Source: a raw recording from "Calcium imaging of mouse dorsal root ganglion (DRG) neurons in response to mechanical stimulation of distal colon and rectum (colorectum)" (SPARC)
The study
The authors image DRG neurons in ganglia still connected to the distal colon and rectum, to characterise how colorectal afferents respond to mechanical and chemical stimuli and where in the ganglia they lie.

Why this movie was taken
It is one of many recordings across mice, spinal levels and stimuli, and was not chosen for what it shows. It films a live ex vivo T12 ganglion of mouse 20201006 (saline group) by widefield. VGLUT2 sensory neurons express GCaMP6f (brighter when calcium rises). The file name gives the stimulus as graded colorectal distension (steps from 15 to 60 mmHg); onset times are not recorded. Only a small share of a ganglion's neurons serve the colon. Left: fluorescence, reduced in size. Right: the same field, aligned, showing each spot's rise over baseline relative to its surroundings (black none, white 5%), lightly smoothed; it hides field-wide changes, and focus shifts, movement or debris can light it up. Rings or crescents during shifts are probably dust. One frame in 7 of 1225 was kept (175), so brief events can be missed. No time stamps; complete recordings of this series last about 30 to 35 s. Scale unknown.

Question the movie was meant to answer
Do any neurons in this ganglion change their calcium signal during colorectal distension, and if so which, when and how?

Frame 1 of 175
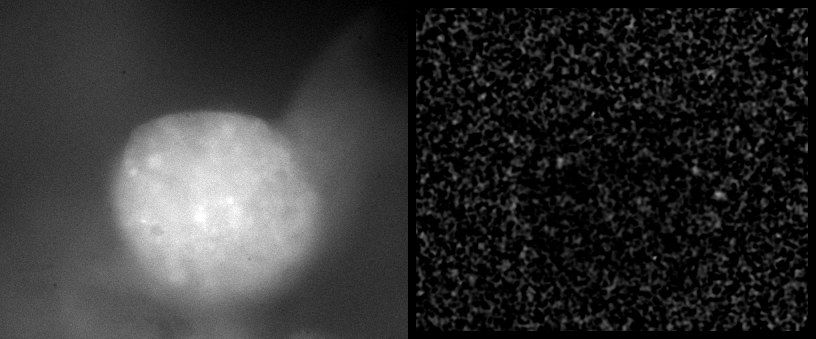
This T12 ganglion holds the cell bodies of sensory neurons whose single axon splits, one branch running to the periphery and the other to the spinal cord. The colorectal afferents among them reach the gut through visceral nerves. When the wall stretches, mechanically gated channels in their endings should depolarise the terminal and trigger spikes. Spikes that invade the soma open voltage-gated calcium channels, and GCaMP6f in the VGLUT2 neurons reports that calcium entry as a brightening that outlasts each spike. The 15 to 60 mmHg steps therefore ask which neurons are recruited, and whether they have low or high thresholds. At this level only a few responders would be expected.

For now the ganglion looks largely at rest. Its somata glow together as a rounded, hazy mass, because widefield light mixes cells at several depths, and a paler tissue band, probably nerve or root, leaves one flank. A few somata are brighter, which may mean more indicator, higher resting calcium or a shallower position, and is not evidence of firing. In the relative-rise map, two or three faint patches near the ganglion's nerve-side margin and one over a bright soma barely exceed noise. They could be slight ongoing activity or edge movement, and only their time course can decide.

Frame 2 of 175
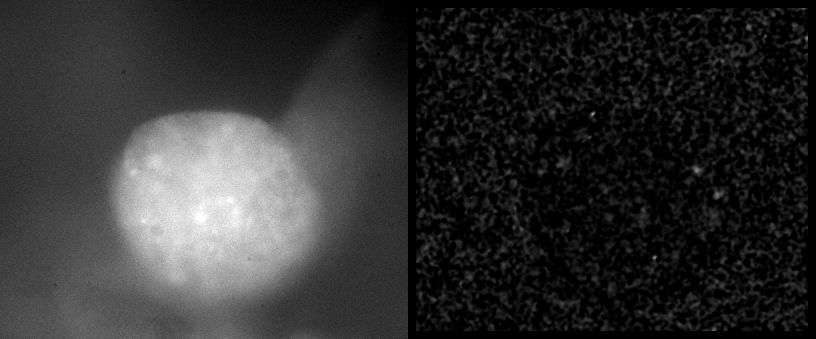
The ganglion stays essentially quiet over this step of roughly 0.2 s, with no soma showing the clear rise expected when a train of spikes invades the cell body and calcium channels open. The two weak patches at the nerve-side margin persist in the same places, one slightly clearer and the other slightly dimmer. That makes pure pixel noise less likely, but GCaMP6f signals usually last longer than this gap, so persistence alone cannot separate low ongoing calcium activity in two neurons from a small shift of the ganglion's edge.

The patch over the bright soma has sunk almost into the background, which weakens the case for activity there. Tiny sharp points, one at the ganglion's far edge and another beside a dark speck, are much smaller than a soma and are probably edge or debris effects. Nothing yet indicates recruitment by distension, whose onset is unknown.

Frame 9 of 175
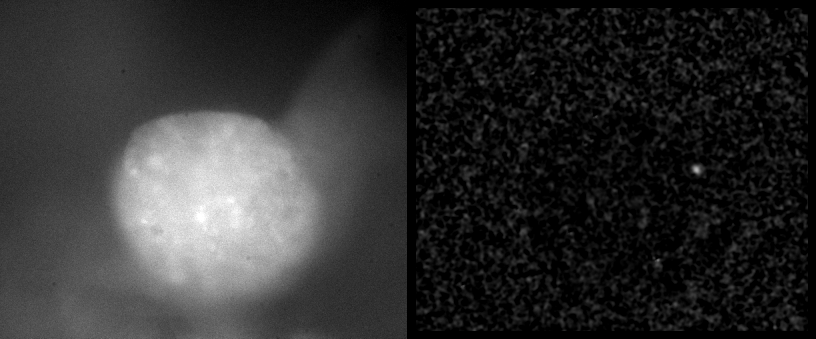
One neuron at the nerve-side margin is now probably taking up calcium. Its weak patch has strengthened over about 1.3 s into a compact, roughly soma-sized spot that stays in place, a rise of at most a few per cent over its surroundings. A gradual climb like this fits repeated spikes invading the soma, each adding calcium faster than pumps and buffers clear it, so that GCaMP6f fluorescence sums. Widefield haze from neighbouring cells would dilute the signal, so the true rise may be larger.

The second, outer marginal patch dimmed into noise within about 0.6 s. That fits a soma clearing calcium after a burst that ended at or before the start of filming, so a second active neuron remains possible although only its decline was seen. Such divergence between neighbours argues against a general edge shift, although a local focus change is still possible. The rest of the ganglion shows no clear response. Because the first signal was already faintly present at the start and the pressure timing is unknown, it could be spontaneous firing or early recruitment of a low-threshold distension-sensitive afferent.

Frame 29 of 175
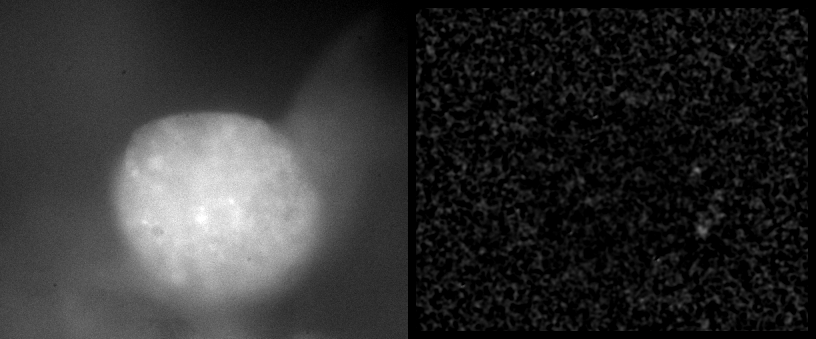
The first marginal neuron probably fired for a few seconds and is now partly clearing its calcium. Its compact spot strengthened to a peak after about 1.2 s, stayed high for nearly 2 s more, then fell to about half over roughly 0.6 s and has levelled off there, well above noise. A plateau followed by partial decay fits spike-driven entry balancing extrusion, then dropping as firing slows, so that pumps and buffers win and GCaMP6f dims. This strengthens the case for real activity.

A second marginal neuron, over a quarter of the ganglion's width farther along the same edge, rose later, over about a second, while the first was still high. It dipped, recovered and is now slightly the stronger of the two. Its broader, blurred signal could come from a deeper soma or from several cells. It is not the outer patch that faded at the start: that lies between the two, and flickered on its own for about half a second near the first neuron's peak.

The ganglion jitters by about a tenth of a soma width, but neither spot's time course follows the jumps. Staggered timing would fit different thresholds or independent spontaneous firing; without pressure timing, neither can be assigned to distension.

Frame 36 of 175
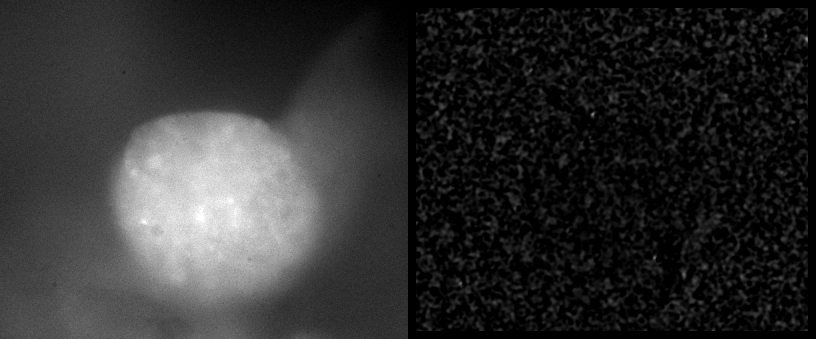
Both candidate neurons at the nerve-side margin have returned close to baseline, leaving no clear responder in the ganglion. The compact site first regained a little strength for about 0.5 s, then faded into noise over roughly the next 0.7 s. A small rebound followed by decay at this speed is plausible for GCaMP6f after a last few spikes, once entry through voltage-gated channels stops and pumps and buffers lower calcium.

The broader site weakened over the same period, spreading into a diffuse haze before it was lost. That near-joint fading could reflect the end of a shared drive, such as a pressure change, but it also weakens the case for independent firing. The ganglion slid back by about a tenth of a soma width just as the final fading began, and a faint arc now follows its flank, so movement may exaggerate the last part of both declines. Any link to distension remains open.

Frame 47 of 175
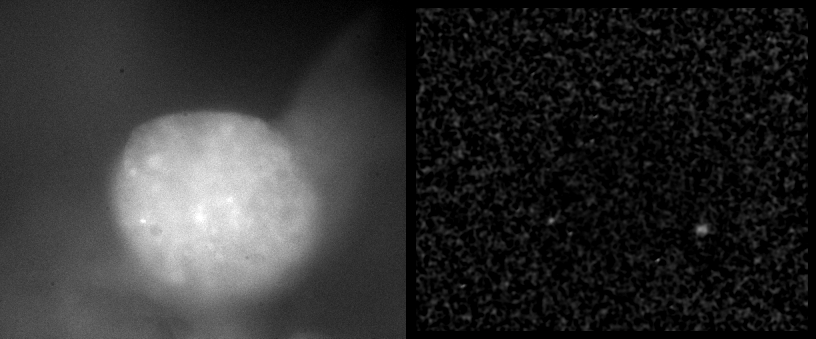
The second marginal neuron is probably taking up calcium again, at the broader site farther along the edge, while the first, compact site stays silent. Its region stayed near noise for over a second, then a faint blur became a soma-sized spot within about 0.4 s, a rise of perhaps 2 to 3% over its surroundings. This is faster than its first climb and fits a tighter burst of spikes opening somatic calcium channels. The spot is now tighter than in its first episode, which suggests one soma. Because the compact site has not returned with it, a local source is more likely than a shift of the whole edge, which strengthens the case for a real responder. A second episode could be a new pressure step or recurrent spontaneous firing.

On the opposite side a small, sharp body brightened abruptly, held for over a second and is now fading. It is narrower than the marginal spots, but its own light nearly doubled in about 0.6 s without a matching change in its size or position, while nearby somata did not change. Movement or defocus would not readily do this, so a small, shallow neuron is a reasonable candidate.

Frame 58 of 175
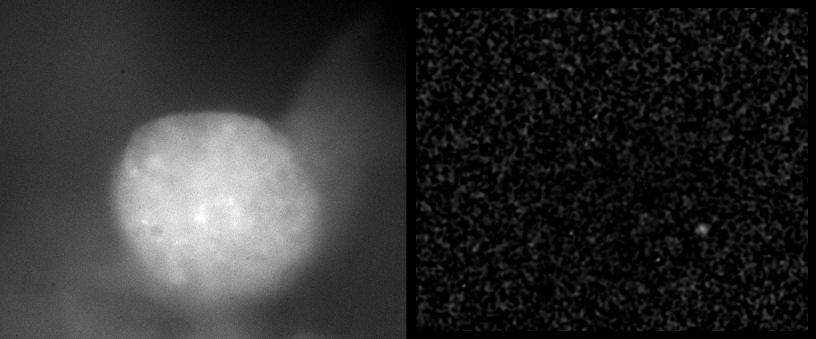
The second marginal neuron probably kept firing for about another second and is now starting to clear its calcium. Its spot brightened modestly beyond the last note's level, peaked about 0.4 to 1.3 s into this interval, then weakened over the remaining 0.7 s or so, though it still stands well above noise. A fast rise, short plateau and slower decline fit a spike burst: somatic calcium entry first exceeds extrusion, then falls behind as firing slows or stops. GCaMP6f unbinding also slows the fall, so the dimming does not mark the exact end of spiking.

No other neuron clearly joins it, and the first marginal neuron stays silent, which favours one active cell over a moving edge. The small sharp body opposite faded to noise while this neuron was near its peak, so the two do not share a time course. A single pressure step or a spontaneous burst could equally explain this episode.

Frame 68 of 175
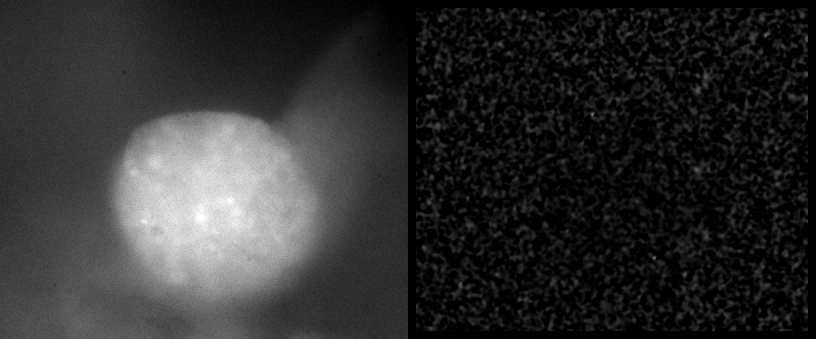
The second marginal neuron has now cleared most of the calcium from its second episode, while the first one is beginning to rise again. The second neuron's spot dimmed steadily and reached noise by about 1.7 s, without the rebound seen in its first decline. Its spiking has probably stopped or become too sparse to offset pumps and buffers. Two rises at this site, each lasting seconds and followed by a fall, strengthen the case for an intermittently active neuron. They do not show whether pressure steps or an intrinsic rhythm drive it.

At the compact site a faint trace emerged from noise about a second ago and is now weak but clear, as renewed spikes invading the first neuron would produce. This handover between two separate cells argues against movement of the whole edge.

A fainter, blurred patch also flickered just inside the margin, barely above noise. It could be weak calcium entry in a deeper neighbour or slight tissue movement, so I would not count it as another responder. The rest of the ganglion shows no clear recruitment.

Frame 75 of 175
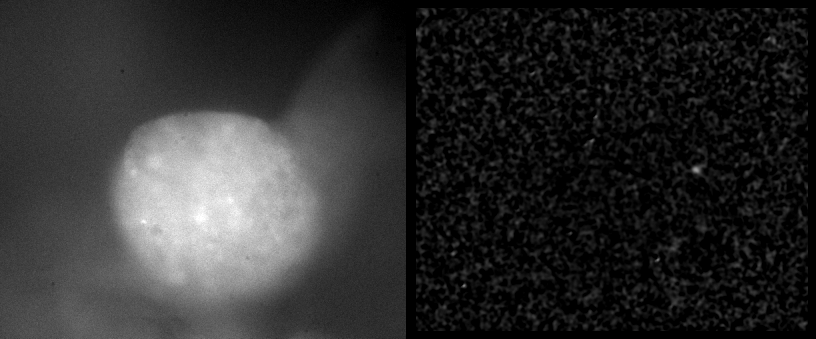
The first marginal neuron is taking up calcium for a second time. At the compact site where it first fired, the faint trace built in uneven steps to a clear soma-sized spot over about 1.3 s, roughly doubling, still at most a few per cent above its surroundings. Such a climb fits renewed spikes invading the soma faster than pumps can clear their calcium, so GCaMP6f signals sum. It is slow beside the second neuron's last onset and had not peaked by the end.

Two marginal neurons have now each shown two episodes: they overlapped at first, and now one rises after the other has fallen. Both could be following successive pressure steps at different thresholds, or each could burst on its own; without pressure timing the rise cannot separate these.

The second neuron shows only a slight residual flicker, and the blurred patch inside the margin comes and goes without building up. Tiny streaks elsewhere suggest slight tissue movement. No further neuron is clearly recruited.

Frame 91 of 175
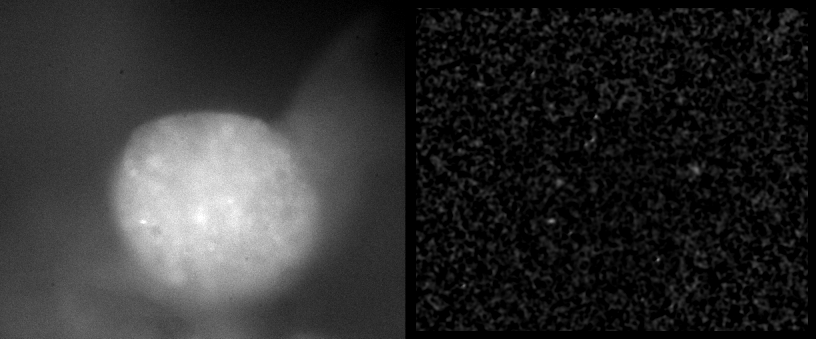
The first marginal neuron probably fired through most of this interval, and its calcium is now slowly falling. Its compact spot peaked about 0.6 s after the last note, stayed fairly high for another 1.5 s or so, then became dimmer and more diffuse, without reaching noise. This drawn-out plateau suggests continued spiking, with calcium entry nearly matching extrusion before the firing rate drops. The second marginal neuron is silent.

Another neuron may have joined on the side away from the nerve: a soft, blurred patch, broader than the marginal spot as a deeper soma would be, emerged over about a second while the marginal cell was still active, and persists. Nearby, the small sharp body that brightened earlier rose again about half a second later and is already weakening slightly. The ganglion makes no unusual jump as they appear, so movement is a poor explanation. Their close onsets could reflect shared drive or coincidence. The brief patches along the nerve-side margin did not persist. None of these sites can yet be tied to a pressure step.

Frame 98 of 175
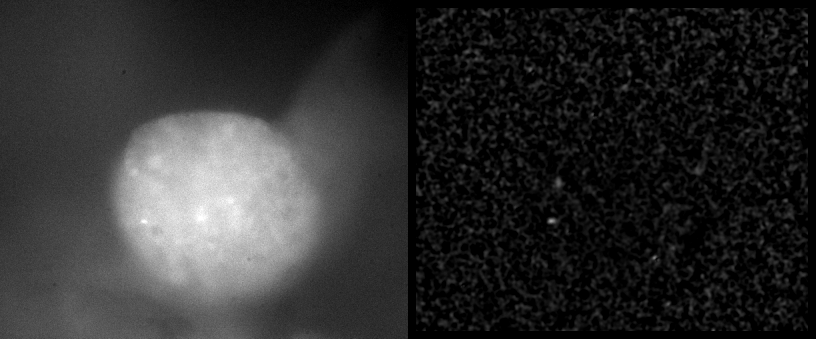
The first marginal neuron probably kept firing for about another second, because its soft spot tightened and brightened slightly instead of continuing to fall. My earlier reading that its calcium was already in decline was premature. It then dropped by more than a third within about 0.5 s and is now weak, though still above noise. Clearance by pumps and buffers after spiking slows would explain this. The ganglion shifted slightly at the same moment and a tiny point inside the margin, probably dust, was displaced, so movement may exaggerate the fall.

The tentative neuron away from the nerve flickered, sank to noise briefly and returned as a small, clearer patch. Its recovery began before the shift, so intermittent spiking is plausible, but its recruitment remains tentative. The small sharp body nearby strengthened instead of weakening, correcting the last note, and now stays bright while the patch beside it wavers, so the two have separate time courses. No common recruitment by distension is evident.

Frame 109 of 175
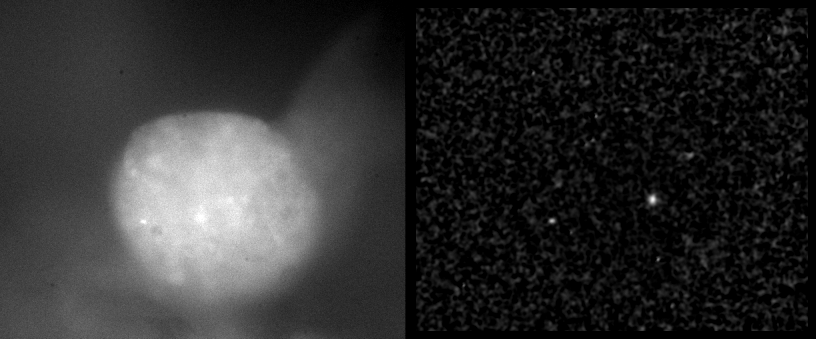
A neuron deep inside the ganglion is now taking up calcium, giving the clearest response so far, and a third marginal neuron rises almost with it. The deep site, next to a bright soma, was silent for the first 0.6 s or so, then a faint blur became a compact, soma-sized spot within about 0.4 s and reached a plateau some 0.5 s later, at over two thirds of the map's 5% range. Such a rise fits a spike burst opening somatic calcium channels. Neighbouring bright somata show no similar change and the ganglion hardly moves, so movement is unlikely.

The marginal spot emerged about 0.3 s after the deep one and is still climbing more slowly. It lies about two spot-widths from the first marginal neuron, which fell to noise as this one appeared, so it is a different cell. Two distant neurons starting together would fit a new pressure step recruiting two afferents, though a chance coincidence of spontaneous bursts is possible.

The tentative neuron away from the nerve strengthened for about a second, then weakened as these rose, without quite reaching noise. The small sharp body stays bright.

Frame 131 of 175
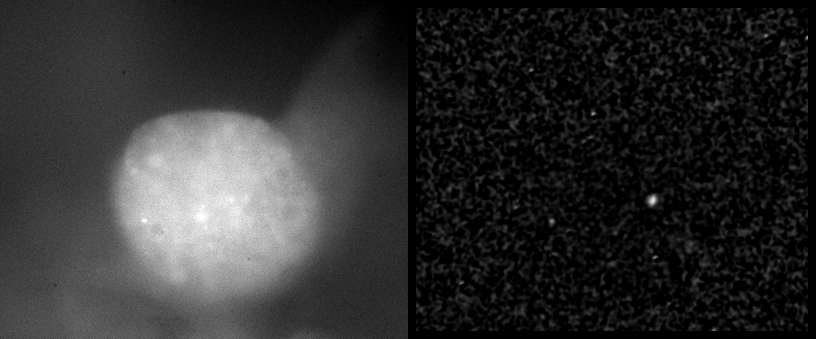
The deep neuron is holding its calcium high, probably because it keeps firing. Its soma-sized spot brightened a little more over the first 0.8 to 1.3 s, then declined only modestly over the next 3 s or so. In related ex vivo recordings, GCaMP6f in DRG somata usually returns to baseline within 1 to 2 s and sums when spikes come faster than about one in 2 s (PMC6513768), so a plateau this long points to continued spiking. A sustained, slowly sagging plateau would fit a slowly adapting stretch-sensitive afferent during a held pressure step, but also tonic spontaneous firing. A lasting focus change is less likely, because nearby somata show no matching rise.

The third marginal neuron peaked about 0.4 s into the interval, then declined gradually and was lost after about 3.3 s, while the first marginal neuron beside it stayed silent. It rose almost with the deep cell but ended much sooner. Shared recruitment with faster adaptation would fit, as would two independent bursts.

Away from the nerve, the tentative soft patch stays weakly raised, dipping only briefly toward the end, and the small sharp body stays bright. No further neuron is clearly recruited.

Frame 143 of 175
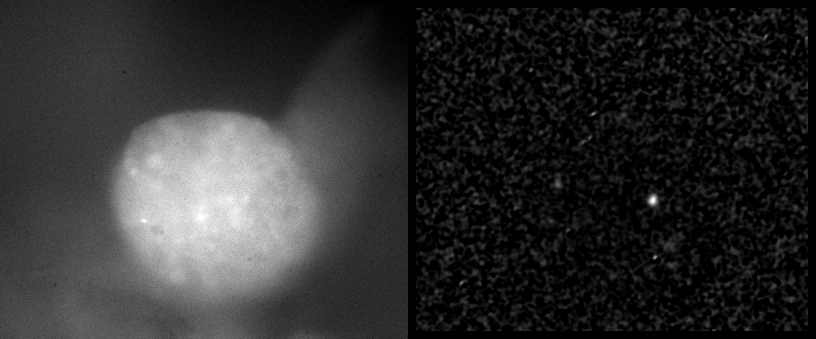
The deep neuron is still firing, most likely, because its calcium has stayed high for another 2 s or so and has stopped sagging. Its soma-sized spot dipped slightly over the first 0.7 s, then recovered to above its level at the start of this interval and held there. With no further entry, pumps and buffers should keep lowering calcium, so the recovery fits continuing or renewed spikes and weakens the slow-clearance alternative, although the dip is small enough to be partly noise. Sustained drive is what a slowly adapting afferent would show during held distension; tonic spontaneous firing would look the same.

The marginal neurons on the nerve side all remain at noise, so the third one has clearly separated from the deep cell it rose with. On the side away from the nerve, the faint soft patch of the tentative neuron has stayed weakly above noise and is slightly clearer now, which would fit sparse ongoing spikes. A small tissue shift just before this interval leaves it in place. The sharp body nearby has dimmed. A diffuse haze between the deep cell and the ganglion's edge also flickers, too weakly to count as recruitment.

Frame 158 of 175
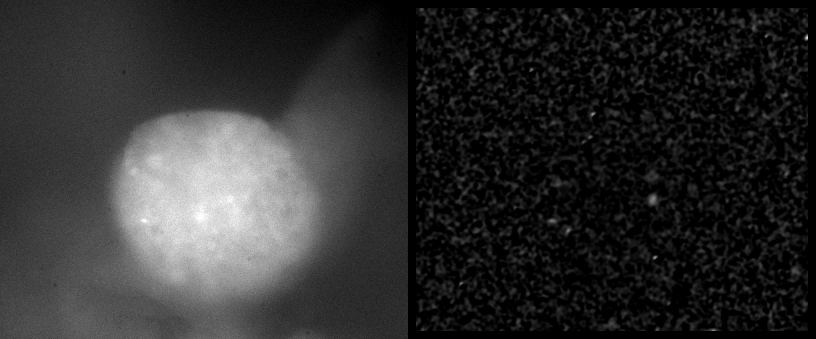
The deep neuron is now losing calcium, probably because its firing has slowed or stopped. Its spot weakened gradually over the first 1.3 s, held nearly level for about 1.1 s, then dimmed more clearly over the last half second or so, though it still stands above noise. A slow sag followed by a faster fall fits spike-driven entry dropping further below pump and buffer clearance. Adaptation during held pressure, a pressure release or the end of a spontaneous burst could each do this. The spot also looks softer at the end, but the ganglion neither moves nor loses sharpness overall, so the fall is mostly real.

The tentative neuron away from the nerve stays weakly raised throughout, slightly weaker than at its best, so low ongoing calcium activity is plausible but its recruitment remains unproven. The small sharp body nearby strengthened again as the deep cell faded, without moving. A faint blur beside the deep cell has only just appeared and cannot yet be called a response. The marginal neurons stay quiet.

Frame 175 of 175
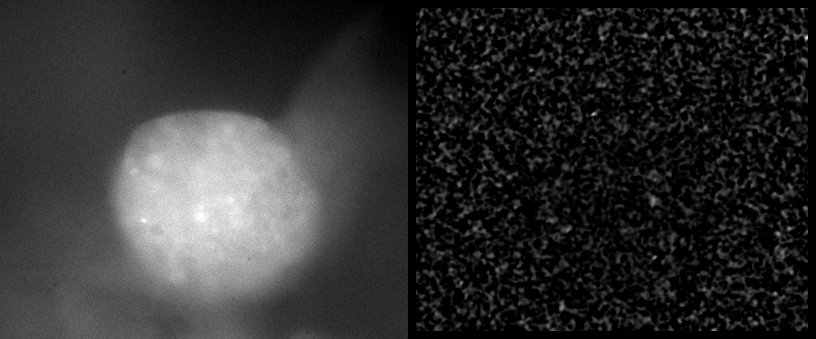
The deep neuron has cleared most of its calcium, while an outer site on the nerve-side margin produces one brief rise. The deep spot fell almost to noise within about 0.7 s, returned weakly for about half a second, sank again and is now faintly back. Sparse residual spikes could explain these returns, but the final map is noisier.

The outer site went from noise to a strong soma-sized spot within about 0.7 s, dropped steeply over the next 0.4 s and was nearly lost soon after. That fits a short spike burst rapidly cleared. It lies between the first two marginal neurons, several spot-widths from either, where a patch was already fading at the start of the recording, so it is probably a fourth marginal cell. The ganglion does not move as it rises. The cell away from the nerve stays weakly raised and the sharp body beside it stays bright.

Overall, the deep neuron's sustained response is the best candidate, with several separate marginal neurons active in turn. Their different time courses argue against a single shared shift, but without pressure timing none can be called a distension-sensitive afferent.

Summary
In this system, gut-wall stretch should open mechanically gated channels in afferent endings. The resulting spikes travel to somata in the ganglion, where voltage-gated calcium entry brightens GCaMP6f. Times are estimates at about 0.19 s per kept frame. Most of the ganglion showed no clear response, but the nerve-side margin held four separate active sites, not one. The first marginal neuron was raised at the start, peaked near 3 s and faded by 6–7 s; it rose again from about 12 s, peaked near 14–15 s and ended by 19 s. The second, over a quarter of the ganglion's width away, was active from about 2.5 to 6.5 s and again from 8 to 12–13 s. A third, close to the first, was active from about 19.5 to 24 s. An outer site was fading at the start, flickered near 3 s and flashed near 31 s. A deep neuron next to a bright soma stayed silent until about 19 s, rose within a second, held a plateau, sagged from about 27 s and was near noise by 30 s, with weak returns. Away from the nerve, a soft patch was weakly raised from about 15 s to the end, and a small sharp body brightened at about 7–10 s and from about 15.5 s onward.

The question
Partly. One deep neuron almost certainly changed its calcium: it is absent in frame 98, strong in frame 109, sustained through frame 143, falling by frame 158 and weak thereafter. Two marginal neurons very probably did so twice each (frames 1–34 and 64–102; frames 13–34 and 44–67), a third once (frames 104–127), and an outer one briefly (frames 164–170), with rises of only a few per cent. The soft patch away from the nerve is weak but persistent. The sharp body near it is less likely to be moving debris, because its light nearly doubled while its size and position hardly changed; a small shallow neuron is possible. The movie cannot show that distension caused any of this, because pressure timing is missing and some signals were present at the start. Thresholds and adaptation cannot be assigned. The map would hide a shared rise, but the ganglion's mean fluorescence fell smoothly by about 3%, as bleaching would, with no step, so a large shared response is unlikely.

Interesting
1. The deep neuron's calcium stayed above half its peak for roughly 10 s, including a small dip and recovery. A related study held each pressure for 5 s (PMC6513768), so this could span about two steps, if the protocol was the same. Another recording from this ganglion at a different focal layer shows a different neuron with a plateau of similar length, starting earlier. It may be a slowly adapting afferent. I am confident of the rise, but not of its cause. Repeating the steps with synchronised pressure, recording its spikes, and tracing from the colon would test this.

2. The deep neuron and the third marginal neuron rose within about 0.4 s of each other, just as the first marginal neuron finished. A new pressure step could recruit two afferents at once, and the third's earlier end could be faster adaptation. One coincidence is weak evidence. If pressure drives it, the pair should start together on every repeat; if they burst spontaneously, they should drift apart.

3. The first two marginal neurons overlapped in their first episodes but alternated later, and the third was active only once its close neighbour had gone quiet. Such turn-taking is hard to explain by edge movement and gives no sign that neighbours were coupled. They could follow different phases of colonic contraction, successive steps or their own bursting. Recording intraluminal pressure, relaxing the muscle with nifedipine (which could also affect neuronal L-type channels), or cutting the nerve would separate these.

